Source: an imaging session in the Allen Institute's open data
# Deep visual cortex with no task to do: responses that double with running and fade as the pupil shrinks

A mouse sat through an hour of flashing photographs with nothing to earn. She ran in bursts, rested for minutes, and at times, to judge by her pupil, seemed close to dozing. Through all of this, 75 excitatory cells deep in her primary visual cortex were shown the same eight pictures, and her state mattered more to them than any surprise on the screen. A change of picture raised their response by about a third. Running nearly doubled it, and in the moments when the pupil was smallest it fell by 40%.

The state they followed was quicker than the pupil, the usual gauge of arousal. Their boost ended within two to three seconds after she stopped running, while the pupil was still wide. Beside these cells lay two less obvious groups. One fired in the blank gaps between pictures. The other stayed almost silent for the whole hour, and most of its cells then answered particular moments of a film.

## The cells and the experiment

The cells lay 375 µm below the surface, a depth that probably corresponds to upper layer 5. Pyramidal cells in that layer combine visual input with feedback from other areas, and they carry much of the cortex's output to the rest of the brain. Here they expressed the calcium indicator GCaMP6f and were imaged 31 times a second in a patch about 350 by 400 µm. A brief rise in fluorescence, called a transient, marks one or more spikes. Around the cell bodies lies the neuropil, a mesh of axons and dendrites. Its glow follows every flash and leaks into every cell's signal, so it has been subtracted and is treated as a separate measurement.

The mouse, a 138-day-old female, was head-fixed on a running disc and had been trained to lick when a repeating picture changed. Her training had used other pictures, and the records list just one earlier session with these eight. On this day the lick spout was withdrawn. Each picture appeared for 250 ms, followed by 500 ms of grey. The picture changed 353 times, and 192 flashes were left out. Five minutes of grey came before and after, and the session ended with ten showings of a 30-second film. She ran during 20% of the flashes, typically at 26 cm/s.

Forty-two cells (56%) were image-driven, meaning that at least one picture reliably raised their fluorescence by more than 1%; about 50 qualify if less neuropil is subtracted. They were selective: 24 of the 42 answered only one or two of the eight. Their inferred firing peaked about 180 ms after a picture appeared. Below, "the response" is their pooled answer to the pictures that drove them. Ranges in brackets are 95% confidence intervals. All measurements come from this one session, and other work is named where it is used.

## Running acts as a switch

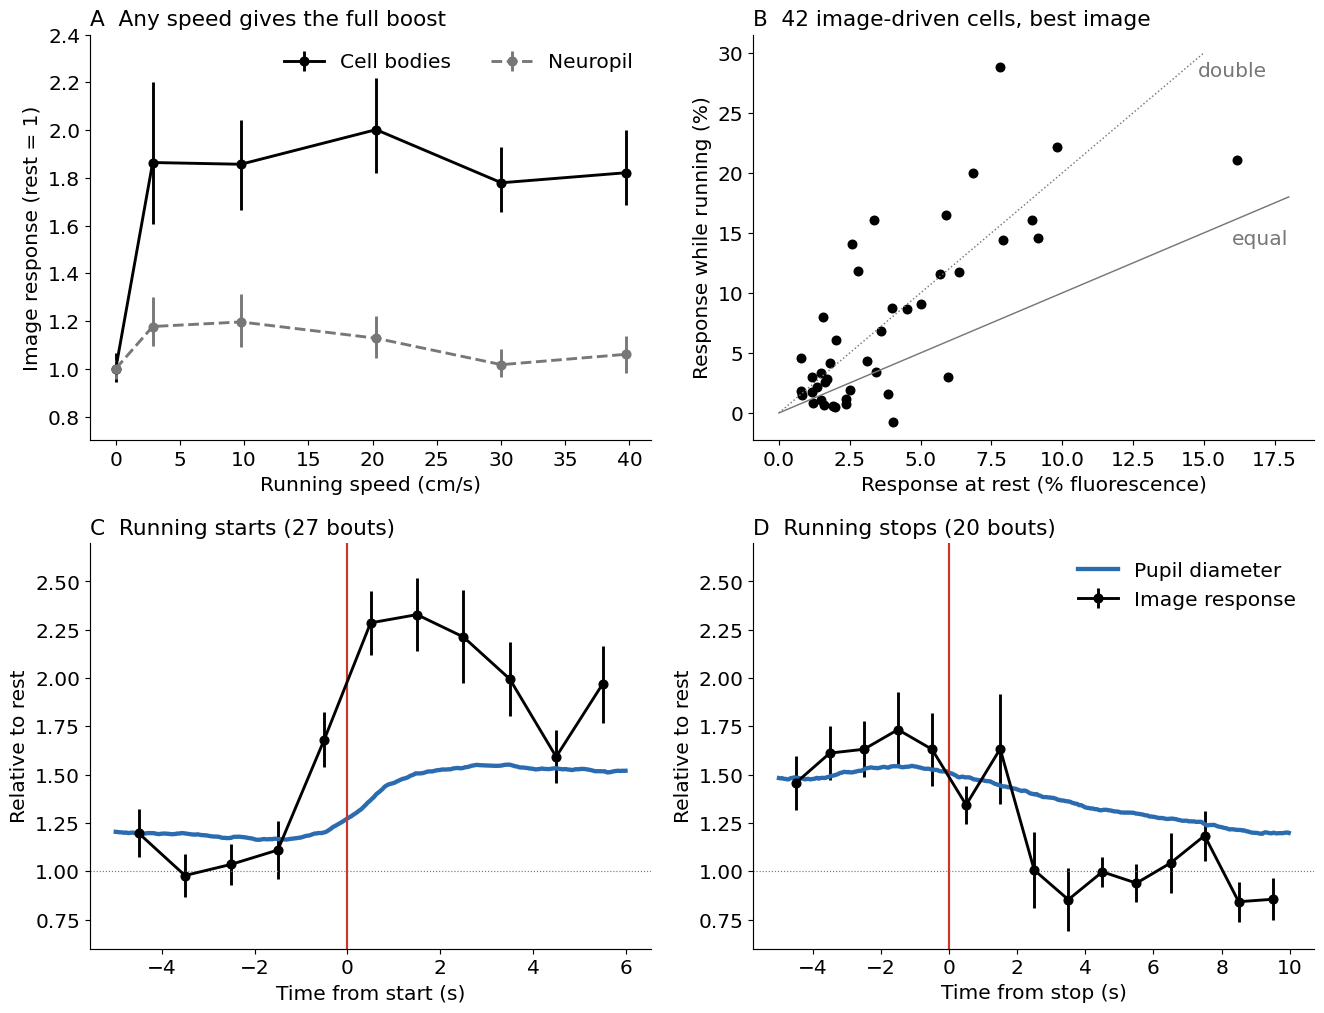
Running multiplied the response by 1.86 (1.72–1.99), and speed made almost no difference (panel A). Speeds of 1–5 cm/s, seen mostly as faster bouts began or ended, gave a factor of 1.86, and a sprint above 35 cm/s gave 1.82. Individual cells differed widely (panel B). Twenty-five of the 42 were significantly boosted, by 1.6 to 5.9 times. The picture could be identified from the population's activity on a single held-out flash 97% of the time during running and 88% at rest, where chance is 12.5%.

The switch was fast in both directions. The response was already 1.7 times its resting size in the second before a bout began, and it overshot to 2.3 times in the first two seconds (panel C). It had eased to about 1.6 by the end of a bout, and returned to its resting size within two to three seconds of the stop (panel D). Between two and five seconds after a stop, the pupil was still 35% wider than usual, yet the response was only 0.94 of its resting value. When running and still moments with similarly wide pupils were compared, running kept a 1.55-fold advantage.

The boost appeared in every third of the session, and it was about as large in the steadier running frames as in the shakier ones. It also reached well beyond each cell's favourite pictures. Over all 75 cells, counting both pictures and gaps, transients were 2.7 times as frequent during running (2.4–3.0), and 54 cells became more active. Firing roughly doubled even while a cell was being shown pictures that did not reliably drive it. The neuropil's flash response, in contrast, grew only 1.10-fold. Running therefore turned up the output of most of the patch while barely enlarging the flash signal in the fibres around it.

Acetylcholine is a plausible cause. Yogesh and Keller (2024, eLife) found that cholinergic axons in mouse visual cortex signal whether the animal is moving rather than how fast. Stimulating those axons enlarged responses in layer 5 but not in layer 2/3. That fits both the depth of these cells and their indifference to speed. The quick ending fits less well. Reimer and colleagues (2016, Nature Communications) found that cholinergic activity decays slowly after a run, together with the pupil, whereas noradrenergic activity peaks near the start and falls quickly at the end. The timing here suggests that a faster signal, perhaps noradrenaline or input from motor areas, is also needed. None of these inputs was measured.

## At rest, the cells fade and recover with the pupil

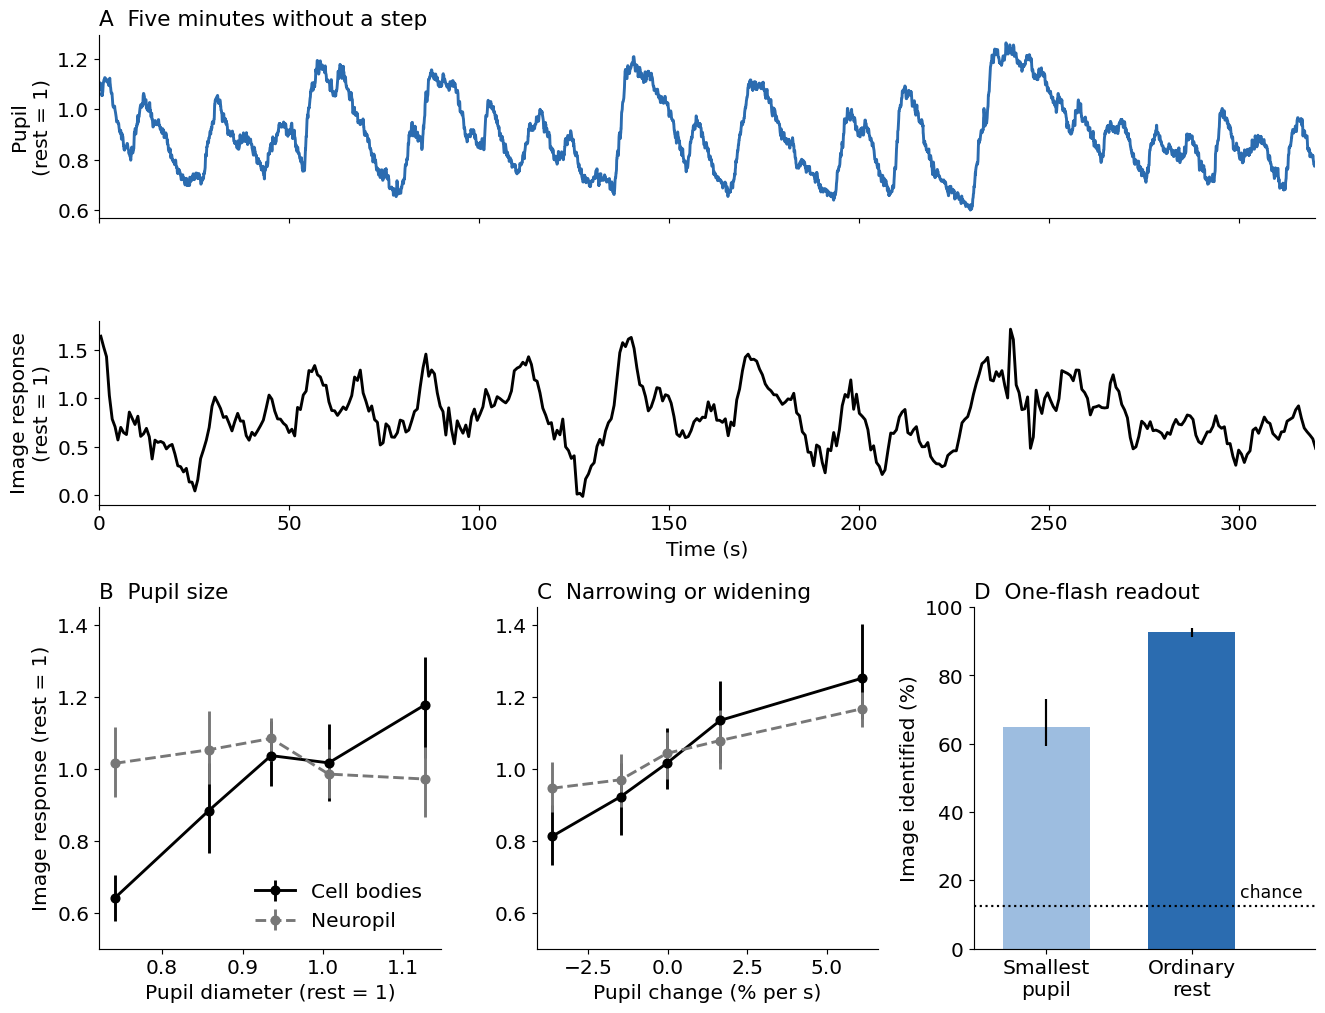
Stillness was not a single state. In one stretch late in the hour, the pupil repeatedly sank to about two thirds of its usual resting diameter and then sprang open, roughly every 27 seconds. The response, averaged over a few seconds, rose and fell with it (panel A; correlation 0.57 in this selected stretch).

The same link held across all settled rest, meaning at least 30 seconds after any running. The pupil fell below about 80% of its usual diameter on 5% of all flashes. The response then dropped to 0.60 (0.53–0.68) of its size at ordinary pupil diameters (panel B). It was lower in nearly every one-minute stretch that contained both conditions, so slow drift does not explain the drop. The cells also lost information. Identification of the picture from one flash fell from 93% to 65% (panel D).

The direction of the pupil's movement mattered as well (panel C). At nearly the same diameter, the response was 1.43 times larger (1.33–1.54) when the pupil was widening than when it was narrowing. The response best matched the diameter measured 1 to 1.5 seconds later, so the cortex changed first and the sluggish iris followed.

A small pupil admits less light, but dimming is an unlikely explanation. The eye stayed fully open, and the neuropil's flash response was unchanged, at 0.99 (0.89–1.11) of normal. The average over all 75 cell bodies fell to 0.74. The neuropil mixes incoming axons with local fibres, but this suggests that visual signals were still reaching the patch while its cell bodies turned less of them into output.

Noradrenergic and cholinergic axons are known to become active about half a second to a second before the pupil widens (Reimer and colleagues, 2016). Their waxing and waning could move these cells toward and away from firing threshold. Head-fixed mice also often fall asleep, and can do so with open eyes (see Turner and colleagues, 2020, eLife). The deepest troughs may have been drowsiness or brief lapses toward sleep, but without an electrical recording that remains a guess.

## Eye position changes which cells answer

The eye moved mostly when the body did. It made about 8 rapid horizontal shifts per minute around running and 0.5 per minute otherwise. Of the 26 shifts made at rest, 25 went in the same direction. After the seven that could be followed undisturbed, the eye crept only about halfway back in a minute. During running it tended to sit on the opposite side of its resting position. The same picture therefore fell on different parts of the retina for long periods.

At rest, 14 of the 42 image-driven cells depended significantly on eye position, after allowing for pupil size and time in the session. Nine preferred one side and five the other. The most extreme cell answered its best picture with a 10.7% rise when the eye pointed one way and 0.6% when it pointed the other. These effects cancelled in the pooled response, which differed by only 4% between the two positions.

They did shape how single cells appeared to react to running. Cells that preferred the eye position typical of running also gained more from running (rank correlation 0.42). Four cells seemed suppressed by running, falling to between a third and a half of their resting response. The shift of the eye alone predicted essentially the whole drop in two of them and a little over half of it in the other two, although each estimate is rough. Another apparent case was a late-firing cell whose overall activity actually rose. With eye position matched, the population boost survived, at 2.0-fold.

The likely mechanism is simple: a shift of the eye slides an edge or texture into or out of a cell's receptive field. In this patch, the enhancement by running looks like a real change in the circuit, whereas much of the apparent suppression may be a change in what the cell was looking at.

## Six cells fire in the gaps

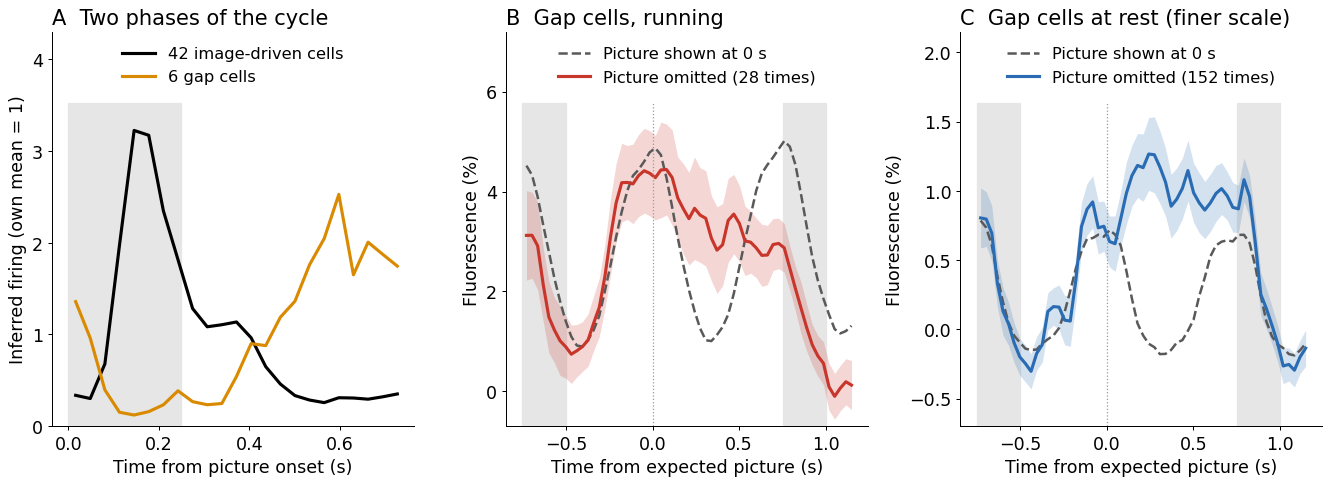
Six cells (8%) worked in the opposite phase to their neighbours (panel A, where grey shading marks the picture). They fell almost silent during each picture and resumed about 200 to 300 ms after it vanished. Between 67% and 93% of their inferred firing came in the last 350 ms before the next flash, where even firing would put 48%. They were scattered 67 to 292 µm apart and were only weakly correlated with one another.

Running raised their pooled firing in the gaps about sixfold (4.3–8.4; compare the scales of panels B and C). Three cells that fired little at rest increased 15 to 30 times, two increased two to three times, and one fell nearly silent. In four, the rise during the gap was plain even before neuropil subtraction. Unlike the image-driven cells, the group owed most of its boost to something that accompanies a wide pupil: with pupil size matched, the factor shrank to 1.7.

Activity that climbs just before a predictable event can look like anticipation. Yet at rest the group fired about as much during minutes of steady grey, with no picture due, as it did in the gaps. Nor did it keep climbing through an omitted flash. At rest, the cells missed their usual dip and levelled off near 1% above baseline, slightly higher than the 0.7% of an ordinary gap (panel C). During running, their fluorescence faded through the long gap, from 4.4% to 2.7% over 28 omissions (panel B). Across the whole field, only three other cells rose significantly during omissions, each by about 1%.

Gap activity also depended on which picture was being repeated. During running, the fluorescence of these six cells alone identified it 31% of the time while the screen was blank, and shuffled labels never exceeded 18%. At rest they managed 15%, close to chance.

The simplest explanation is that each picture inhibits these cells. At rest they merely resume their background firing, whereas during running they seem to rebound briefly, by an amount that depends on the picture. Garrett and colleagues (2020, eLife) found ramping between flashes to be prominent in VIP interneurons and rare in excitatory cells of the upper layers. Those interneurons ramped further during omissions, but only with familiar pictures, and these pictures were nearly new. Nitzan and Buzsáki (2025, Science Advances) also found no distinct spiking response in visual cortex at the moment of an omission, although firing there went on ramping through it.

## A changed picture does little more than a pause

The response to a changed picture was 1.31 times (1.21–1.44) the response to the last repeat before it. The exact factor depends on how the response is measured, ranging from 1.1 to 1.7. Yet the same old picture, returning after a single omitted flash, was enhanced by 1.30 times. In fluorescence, an extra 750 ms of grey was about as effective as a change. In inferred firing, a change kept a modest lead of 1.2 times (1.05–1.39).

The advantage of a change was about equal during running (1.32) and rest (1.27), so state and repetition seem to scale the response separately. The mouse barely reacted: her pupil widened by about 1% and she may have slowed briefly when running, both near the limit of detection. Recovery from adaptation, for example at depressed synapses, could explain the cells' behaviour without a special change signal. The neuropil did tell the two events apart, gaining 1.64-fold from a change but only 1.15-fold from a pause. That hints at a picture-specific adaptation in the surrounding fibres that outlasts one missing flash.

## Silent cells wake for the film

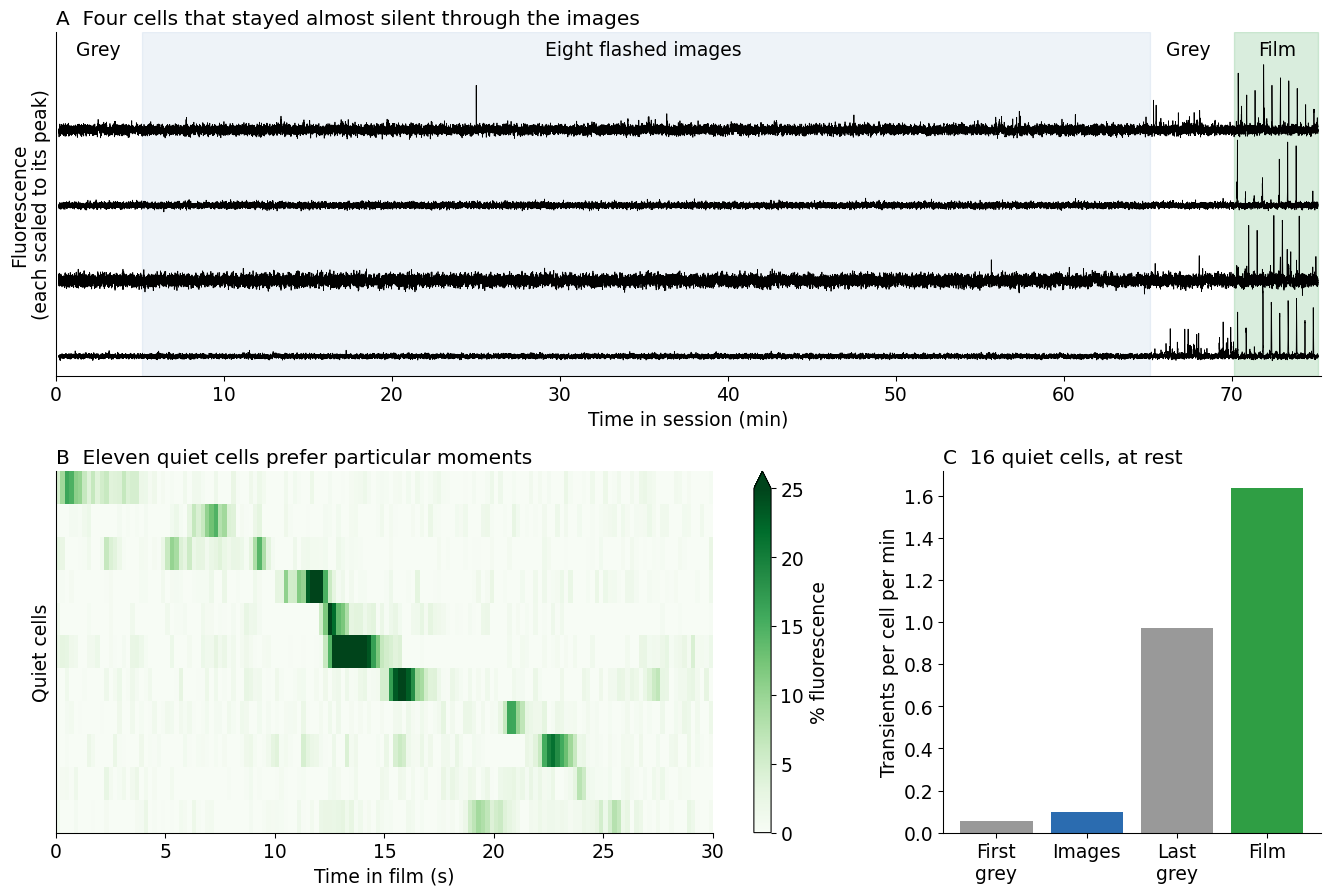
Activity during the pictures was unevenly shared. The busiest fifth of the cells produced 56% of all transients, while 16 quiet cells each produced 15 or fewer in the hour. Those 16 gave 108 transients in sixty minutes of pictures and then 152 in five minutes of film (examples in panel A). The mouse ran more and had a wider pupil during the film, but that does not explain the difference. Counting only still periods, their rate rose from 0.10 to 1.64 per minute (panel C), and the rise remained at ordinary pupil sizes. It also held when quiet cells were chosen from the first 45 minutes alone and the film was compared with the last 15.

Eleven of the 16 fired at repeatable moments of the film, typically for about a second (panel B, ordered using separate showings). That share is probably inflated, since a cell that ignored the pictures usually had to fire at some other time to be detected. Their median peak was an 18% rise in fluorescence, against 0.35% for their best picture. Across the whole field, 45 cells followed the film reliably, and the strength of a cell's picture response said nothing about whether it would (rank correlation 0.06). The quiet cells probably need a particular combination of shape and motion, which a film is far more likely to supply than eight stills.

Narrow tuning may not be the whole story, because some quiet cells stirred in the grey that followed the flashing. One had no transients in the first 65 minutes and 44 in the final grey period. Even without that cell, the quiet group's rate at rest was 0.44 per minute in the last grey period, against 0.06 in the first. A release from an hour of inhibition is one guess. A change of state is another, as the pupil was a fifth wider in the last grey period than in the first.

Ten cells (13%) met none of the criteria for pictures, gaps or film. Even they were not inert. Three had reliable picture responses below the 1% threshold, one appeared to fire just after a particular picture vanished, and two were about nine times more active in the final grey period than during the pictures. Cells that never fired would mostly have gone undetected, so the truly unresponsive share is probably larger.

## What this session can and cannot say

Resting responses fell by 28% from the first third of the hour to the last, which might suggest that the cells were growing used to fairly new pictures. But responses during running fell by only about 5%, and the focal plane seems to have drifted. Cells that dimmed lost response and cells that brightened tended to gain it (rank correlation 0.61), so this session cannot establish slow habituation. The comparisons of running, pupil and repetition rest on conditions that alternated many times, and are much less exposed to that problem. With one mouse and one depth, it also cannot show which features are special to layer 5, to recently introduced pictures or to passive viewing.

It does show how much the output of a small patch of deep cortex varies while the pictures stay the same. The response spanned roughly a threefold range from the smallest pupil to running. The position of the eye helped decide which cells took part, and a fifth of the cells barely took part until the pictures ended.

